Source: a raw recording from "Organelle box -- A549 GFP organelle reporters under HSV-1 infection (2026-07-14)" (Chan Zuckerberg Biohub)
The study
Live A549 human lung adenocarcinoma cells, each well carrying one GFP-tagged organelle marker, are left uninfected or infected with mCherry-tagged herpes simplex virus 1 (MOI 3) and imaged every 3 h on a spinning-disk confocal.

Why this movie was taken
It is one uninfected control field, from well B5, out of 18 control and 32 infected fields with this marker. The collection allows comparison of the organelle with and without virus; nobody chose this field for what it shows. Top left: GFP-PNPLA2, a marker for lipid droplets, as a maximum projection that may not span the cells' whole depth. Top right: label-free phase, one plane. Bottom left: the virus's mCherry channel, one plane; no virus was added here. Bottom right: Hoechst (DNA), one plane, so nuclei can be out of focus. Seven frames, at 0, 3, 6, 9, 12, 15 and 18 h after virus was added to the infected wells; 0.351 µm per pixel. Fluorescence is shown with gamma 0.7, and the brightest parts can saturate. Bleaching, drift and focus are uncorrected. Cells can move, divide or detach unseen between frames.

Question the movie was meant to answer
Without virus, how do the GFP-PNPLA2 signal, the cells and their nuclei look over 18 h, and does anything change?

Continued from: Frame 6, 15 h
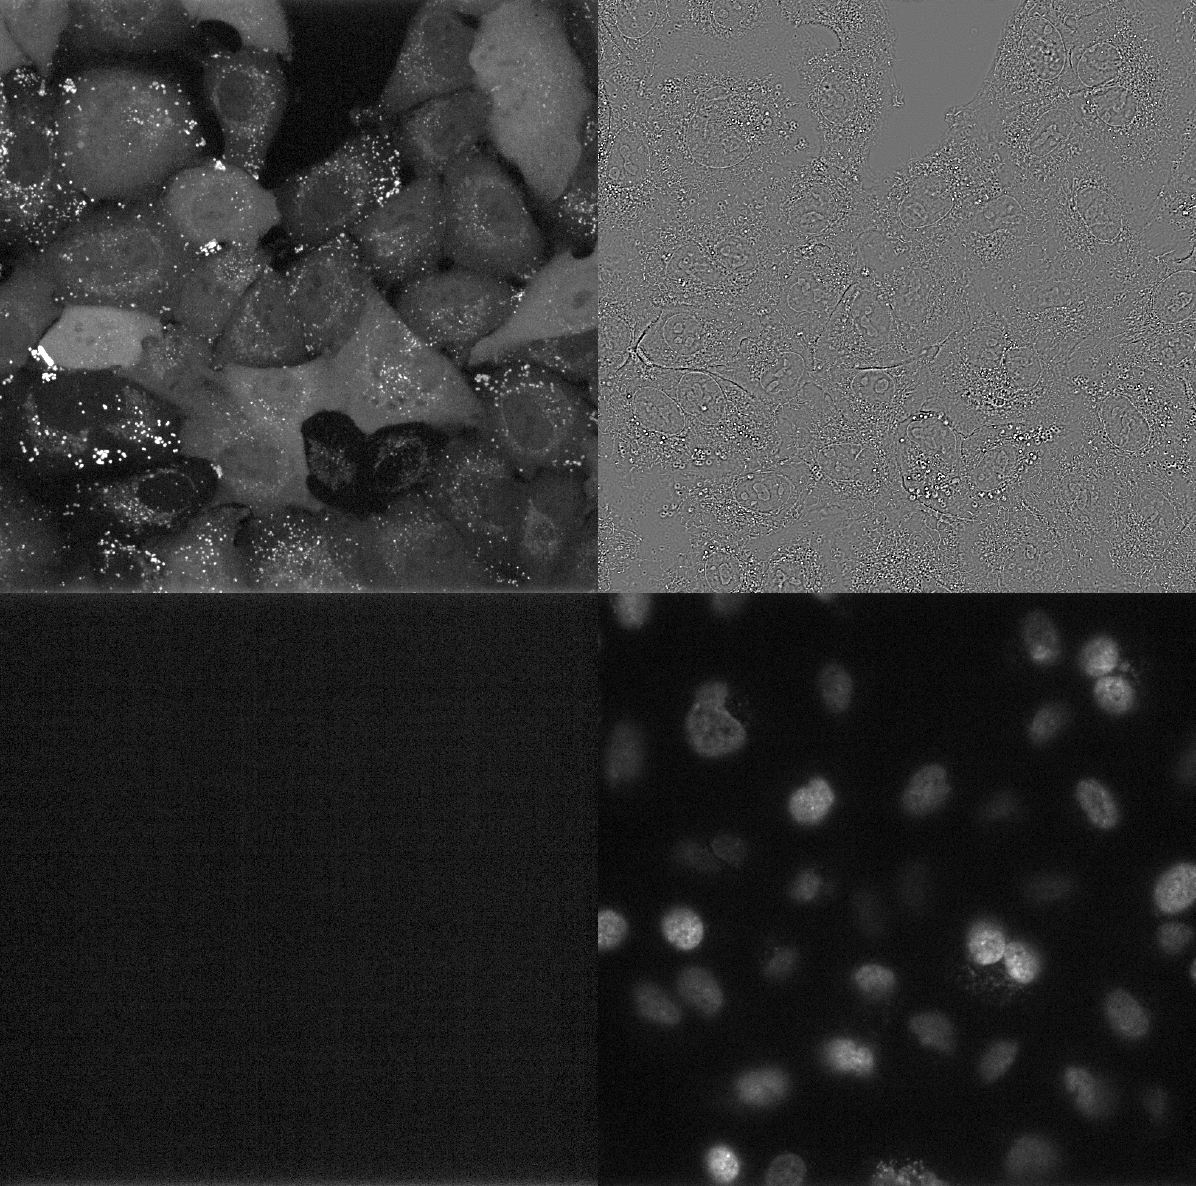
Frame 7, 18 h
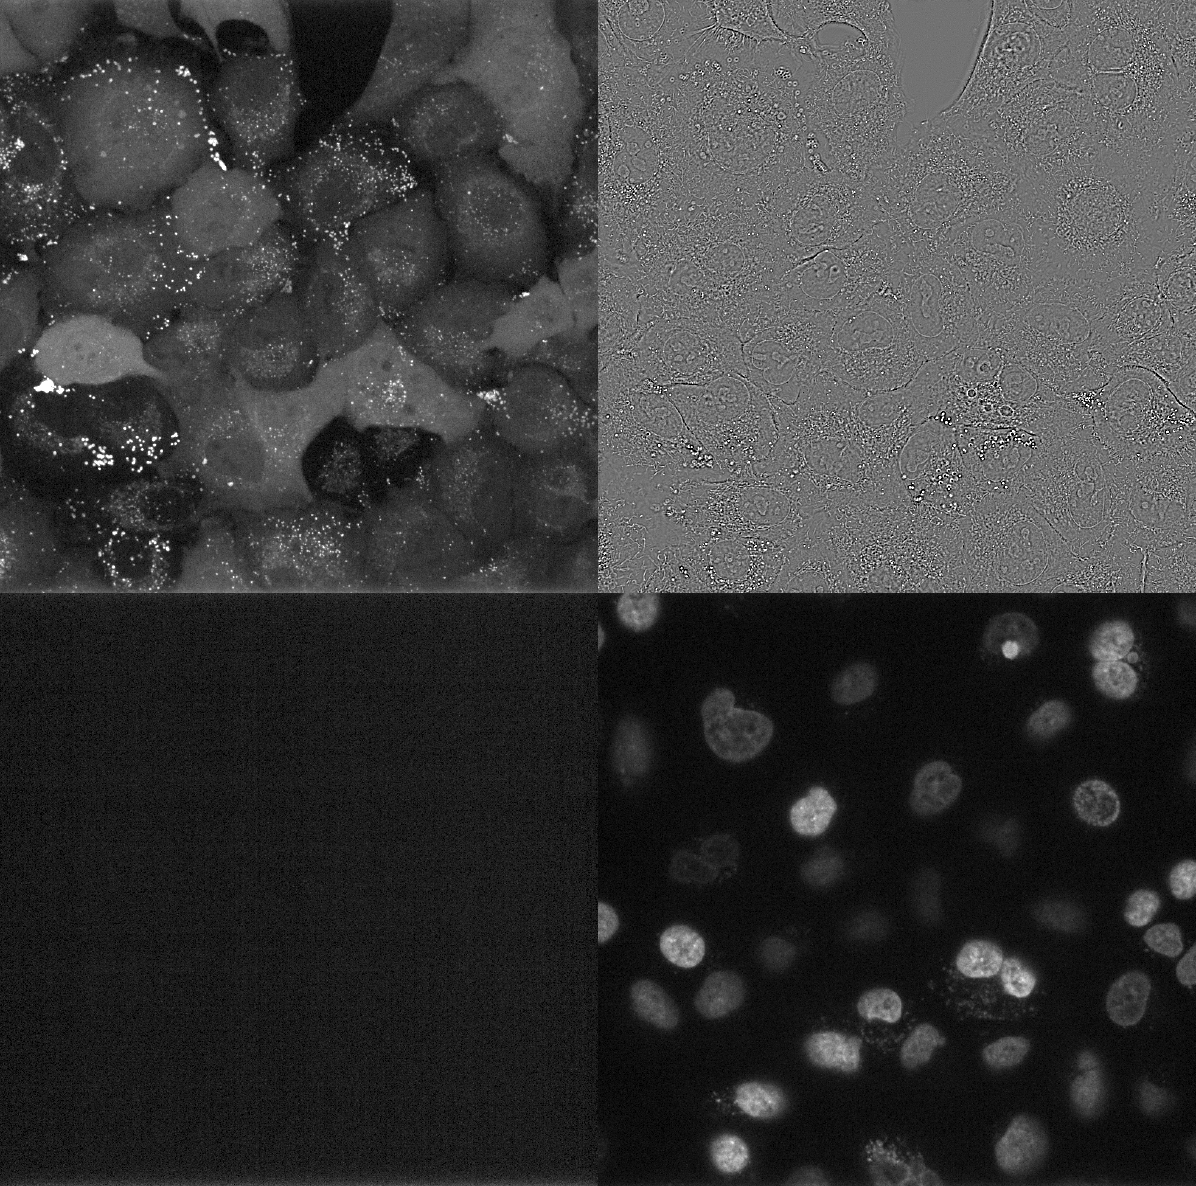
The cells are still proliferating at 18 h. The strongly expressing cell at the right-hand edge has become two smaller cells with separate nuclei and similar diffuse PNPLA2, so it probably divided between frames. In the right-hand group, another nucleus has become round with granular, rimmed chromatin, and its cell looks rounder, probably prophase. The upper gap narrows as neighbouring cells spread. The upper-right pair of nuclei stays pressed together in one PNPLA2 territory with a small round Hoechst-positive body alongside, probably a micronucleus; this favours a binucleate cell after faulty division.

PNPLA2 puncta gather at the large upper-left cell's border, where a matching row of refractile bodies supports a droplet identity. The lower-left cells' coarse puncta cluster along their lower side, showing continued rearrangement without a uniform change.

The central paired-nucleus cell again contains large vacuoles, suggesting recurring endocytic swelling. The Hoechst-positive cytoplasmic specks on the same side, seen on and off since 3 h and now strong, could be dye in lysosomes or mitochondrial DNA. The condensed Hoechst body is sharp and bright again, so its earlier fading was probably focus, not digestion. mCherry stays at background: division, vacuolation and droplet clustering all occur here without virus.

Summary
A549 cells store fatty acids as triglyceride in lipid droplets. In other work, the lipase PNPLA2 exchanges between a cytosolic/ER pool and droplet surfaces, where CGI-58 activates it and G0S2 inhibits it (PMC3198459). Its GFP tag reports location, not lipolysis.

At 0 h the uninfected cells formed islands, with widely differing diffuse pools and puncta that are probably droplets. They migrated from 3 h and largely merged by 6 h (open substrate about 34% to 16%), though contacts broke and a gap reopened at 9 h. One division was inferred by 6 h and another by 12 h, when one cell was in anaphase, a neighbour looked metaphase-like, and the granular cell had rimmed chromatin. By 15 h, paired cells occupied these last three sites, and the sheet had nearly closed (about 3% open at 18 h). Another probable division and a probable prophase appeared at 18 h.

Puncta coarsened, dispersed and regrouped cell by cell; compact clusters at cell edges were visible from 6 h. Droplet transport or cell reshaping could explain this. Most nuclei stayed in interphase. One condensed Hoechst body persisted, its fading at 15 h probably due to focus.

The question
Without virus, the culture stays viable but not static. Cells crawl, divide and crowd (0, 6 and 15 h); nuclei remain mostly interphase, with mitoses clearest at 12 h. PNPLA2 keeps its punctate and diffuse pools, but their balance and arrangement differ between neighbours and change within cells, without a uniform shift. mCherry stays at background throughout. A control field from another well also fills in and keeps mCherry at background.

The movie answers this clearly for migration, proliferation and absence of mCherry, but only partly for PNPLA2 and fine nuclear changes: sampling is every 3 h, and projection depth and focus vary. Droplet clustering (6 to 18 h), vacuoles (3 to 9 and 18 h) and rimmed chromatin (12, 18 h) therefore cannot alone indicate infection. One field gives no rates.

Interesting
1. The presumed daughters in the upper-right group may have rejoined. A boundary and hole separated them at 9 h; the boundary was gone by 12 h, and from 15 h two touching nuclei lie in one smooth GFP-positive territory, with a small Hoechst-positive body, probably a micronucleus, beside them at 18 h. Late cytokinesis failure is my favoured reading; fusion or overlap is possible, and confidence is moderate. Membrane-labelled z-stacks every few minutes would distinguish them.

2. The granular cell is rich in refractile bodies but lacks bright PNPLA2 puncta (6 h), and both daughters keep this pattern (15 h). It may express little reporter, or its granules may not be droplets. The pattern is clear, its cause uncertain. Neutral-lipid and lysosome dyes plus anti-GFP staining would test this.

3. The paired-nucleus cell's vacuoles come and go (3 to 9 h, lost at 12 h, large again at 18 h), with Hoechst specks on the same side. Endosomal or lysosomal swelling, perhaps from dye or light stress, is plausible but unproven. Dextran uptake, LAMP1 labelling and no-Hoechst or reduced-light controls would test it.

